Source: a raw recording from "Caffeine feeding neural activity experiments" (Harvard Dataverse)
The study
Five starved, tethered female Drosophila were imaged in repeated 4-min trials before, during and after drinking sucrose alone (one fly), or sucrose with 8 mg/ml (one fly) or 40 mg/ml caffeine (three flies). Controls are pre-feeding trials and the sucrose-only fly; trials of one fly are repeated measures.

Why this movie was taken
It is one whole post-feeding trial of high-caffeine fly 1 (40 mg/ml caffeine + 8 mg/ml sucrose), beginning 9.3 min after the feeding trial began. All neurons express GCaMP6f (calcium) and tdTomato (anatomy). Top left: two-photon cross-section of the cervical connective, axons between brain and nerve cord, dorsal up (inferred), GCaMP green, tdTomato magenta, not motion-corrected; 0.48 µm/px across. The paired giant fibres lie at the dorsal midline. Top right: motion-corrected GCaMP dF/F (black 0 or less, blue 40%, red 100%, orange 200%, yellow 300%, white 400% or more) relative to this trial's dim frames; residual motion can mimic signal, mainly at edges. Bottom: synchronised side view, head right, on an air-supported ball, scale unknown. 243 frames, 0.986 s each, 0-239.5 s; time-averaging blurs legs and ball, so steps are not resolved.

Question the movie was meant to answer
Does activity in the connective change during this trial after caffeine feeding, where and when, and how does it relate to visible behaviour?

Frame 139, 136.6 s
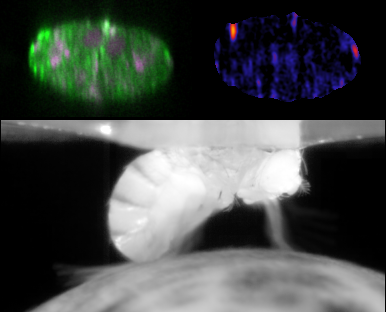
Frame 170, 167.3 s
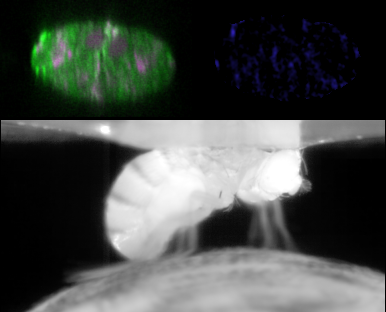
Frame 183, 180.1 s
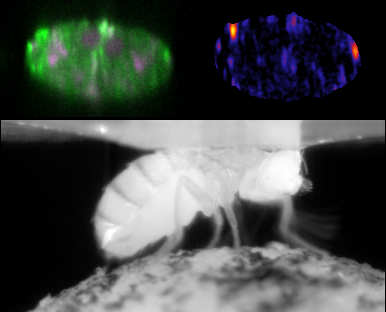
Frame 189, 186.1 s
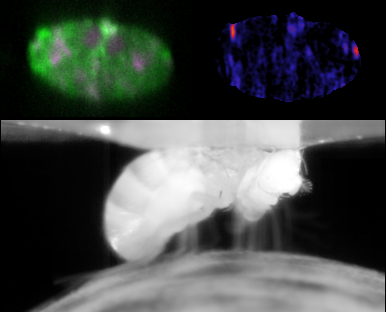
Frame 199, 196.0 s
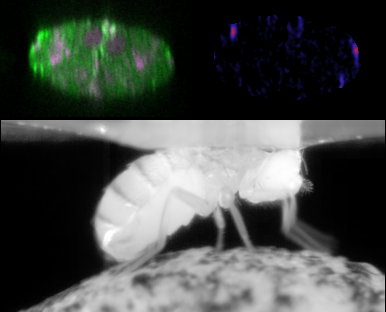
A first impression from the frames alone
A dorsal-midline axon fires in multi-second packets inside continuous running, while its neighbours stay quiet. Seen: the profile rises almost alone at 168.2-171.2 s to about 75-100% dF/F, and again at 214.8-218.7 and 224.7 s. Raw GCaMP is brighter too. It falls to near baseline at 118.8, 165.3-167.3 and 191.0 s although the ball still blurs and the abdomen stays curled. Known: in other flies many walking-related descending axons encode turning more than speed (PMC9605690). Inference: it selects a sub-mode of walking (turn, vigour or walking direction) rather than walking itself. Local calcium is favoured over displacement because aligned central and lateral spots need not appear with it.

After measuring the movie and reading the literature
A nerve-fibre spot bursts while flies run
In the cable between a fly's brain and nerve cord, a spot at the top midline lights up in bursts of about one to several seconds while the fly runs, in a pattern that ball blur does not explain; a similarly placed spot appears in a fly given only sugar.

A spot at the top midline of the fly's neck connective, beside the giant fibres, switches on in bursts while the animal runs. What it encodes cannot be tested here: ball velocities, step timing and cell identity are all missing.

The reader's main packet is accurate. Three frames at 0% dF/F are followed by 78, 79, 89 and 111% while the left lateral spot dies away; raw GCaMP rises 77% and tdTomato 6%. Smaller fluctuations are less clean: GCaMP and tdTomato at the spot co-vary within running (partial r 0.46-0.61 in four movies). Averaging 16 scans per frame may shorten or merge bursts, and clipping at zero plus a dim-frame baseline makes troughs look emptier than they are. Neither creates the packet, which is present in the raw channel; raw troughs are at or slightly above the resting level.

The wording needs trimming. Twenty of 29 bouts exceed one frame, and the left spot is quiet in only 24 of 74 bright frames.

The signal belongs to running: it exceeds 50% in 57 of the 109 most blurred frames and 1 of the 61 stillest. Within running, ball blur explains at most 3% of it, even with slow indicator decay. Blur is a weak speed measure, so true speed is not excluded. Abdomen pixels do predict the spot across trials in 4 of 4 tests in two flies, and tdTomato in 0 of 4. But they also predict other spots, and the part unique to this one is small (0.15-0.38, above chance in 3 of 4). The signal therefore varies with visible posture beyond running or not, largely in common with other axons.

Turning is the leading guess. An adjacent midline site is opposed to the spot in dF/F in 4 of 4 movies, with tdTomato not opposed. Against it, the opposition is weak in raw GCaMP of the caffeine fly (-0.14, -0.12), the site was chosen from these movies, and ball-streak orientation shows nothing. 'Selects' implies command; one frame per second cannot separate command from feedback.

The sucrose-only fly has a similarly placed spot in 2 of 2 trials, so caffeine is not required for such a spot; the low-caffeine fly shows no clear counterpart. With one fly per control condition and no cell identity, I claim nothing about flies in general.

The passages of the source paper that I read do not mention this axon. The nearest paper, PMC9605690, already shows dorsal walking axons whose activity within walking reflects turning more than speed; ascending and identified descending turn cells are known too. What remains is one more example, which the archive's ball data, if included, could resolve.

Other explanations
1. Motion, focus or bleed artefact. For: dorsal edge; GCaMP-tdTomato partial r 0.46-0.61; shifts, tdTomato, blur and drift explain 26-29% of within-running variance. Against: 77% versus 6% in the packet; abdomen pixels do not predict tdTomato (0 of 4). About 5% for the packets, more for small fluctuations.

2. Running or speed seen through slow GCaMP. For: strong running/rest difference; blur saturates. Against: near-baseline seconds amid running, R2 at most 0.03. About 25%.

3. Turn- or asymmetry-related axon (DNa01/DNa02-like or an ascending turn neuron). For: adjacent opposed site in 4 of 4 movies in dF/F. Against: weak in raw GCaMP of the caffeine fly, no yaw, streak orientation uninformative. About 45%.

4. Abdomen or body posture signal. For: abdomen pixels predict it. Against: they predict other spots too; turning also moves the abdomen. About 20%.

5. Ball pushing or backward walking (dMAN, MDN). Against: packets last during continuous blur, but ball direction is unresolved, so backward walking is not directly excluded. About 5%.

6. Caffeine-specific. Against: 2 of 2 sucrose trials of one fly show a similar spot. The comparison has one fly per control dose. Under 5%; additional to, not exclusive of, the others.

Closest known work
Nearest: PMC9605690 (opened). Nearly 100 descending axons in the same connective section; walking axons in the dorsal connective; within walking, activity explains turning (~60%) better than speed (~30%), with side-segregated axons. Same: dorsal walking-related axon whose variation within walking is not mainly speed. Differs: descending neurons only, yaw measured. Left as new here: only a further example, pan-neuronal, at a particular midline site in 2 flies.

PMC10076225 (opened): ascending walk pair SS29579 and turn pair SS51046, the latter poorly predicted by walking regressors and asynchronous. Identified cells; neurons with major abdominal-ganglion innervation not included.

PMC6197219 (opened): DNa01 left/right events with turning; dMAN with ball pushing; MDN with backward walking.

PMC12778575 (opened in part): five descending types correlated with steering.

PMC9411199 (opened): source paper.

PMC12279373 (abstract only): sustained and transient steering neurons.

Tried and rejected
Ball-streak orientation as turning proxy: no relation; decoder with blur, coherence and orientation at chance within running, r 0.19/0.11. Leg-pixel decoder: predicts the spot (0.44/0.27), but also tdTomato in the caffeine fly (0.60/0.38), so not used. Abdomen decoder first looked specific; a wider test showed it is not. It also predicted a nearby raw GCaMP site weakly (0.29 above chance, 0.19 not). Side-view correlation maps for the spot replicate weakly, 0.27, against 0.67 for the left lateral spot. Lag analysis: peak at 0 to +1 frame, too coarse for direction. Low-caffeine fly: best candidates bright in 6 and 17 frames, half-split abdomen r 0.23-0.30 without a null, one unrelated to blur. Shift-test p values have a floor near 0.004 and trials within a fly are repeated measures. One script crashed part way and was rerun.

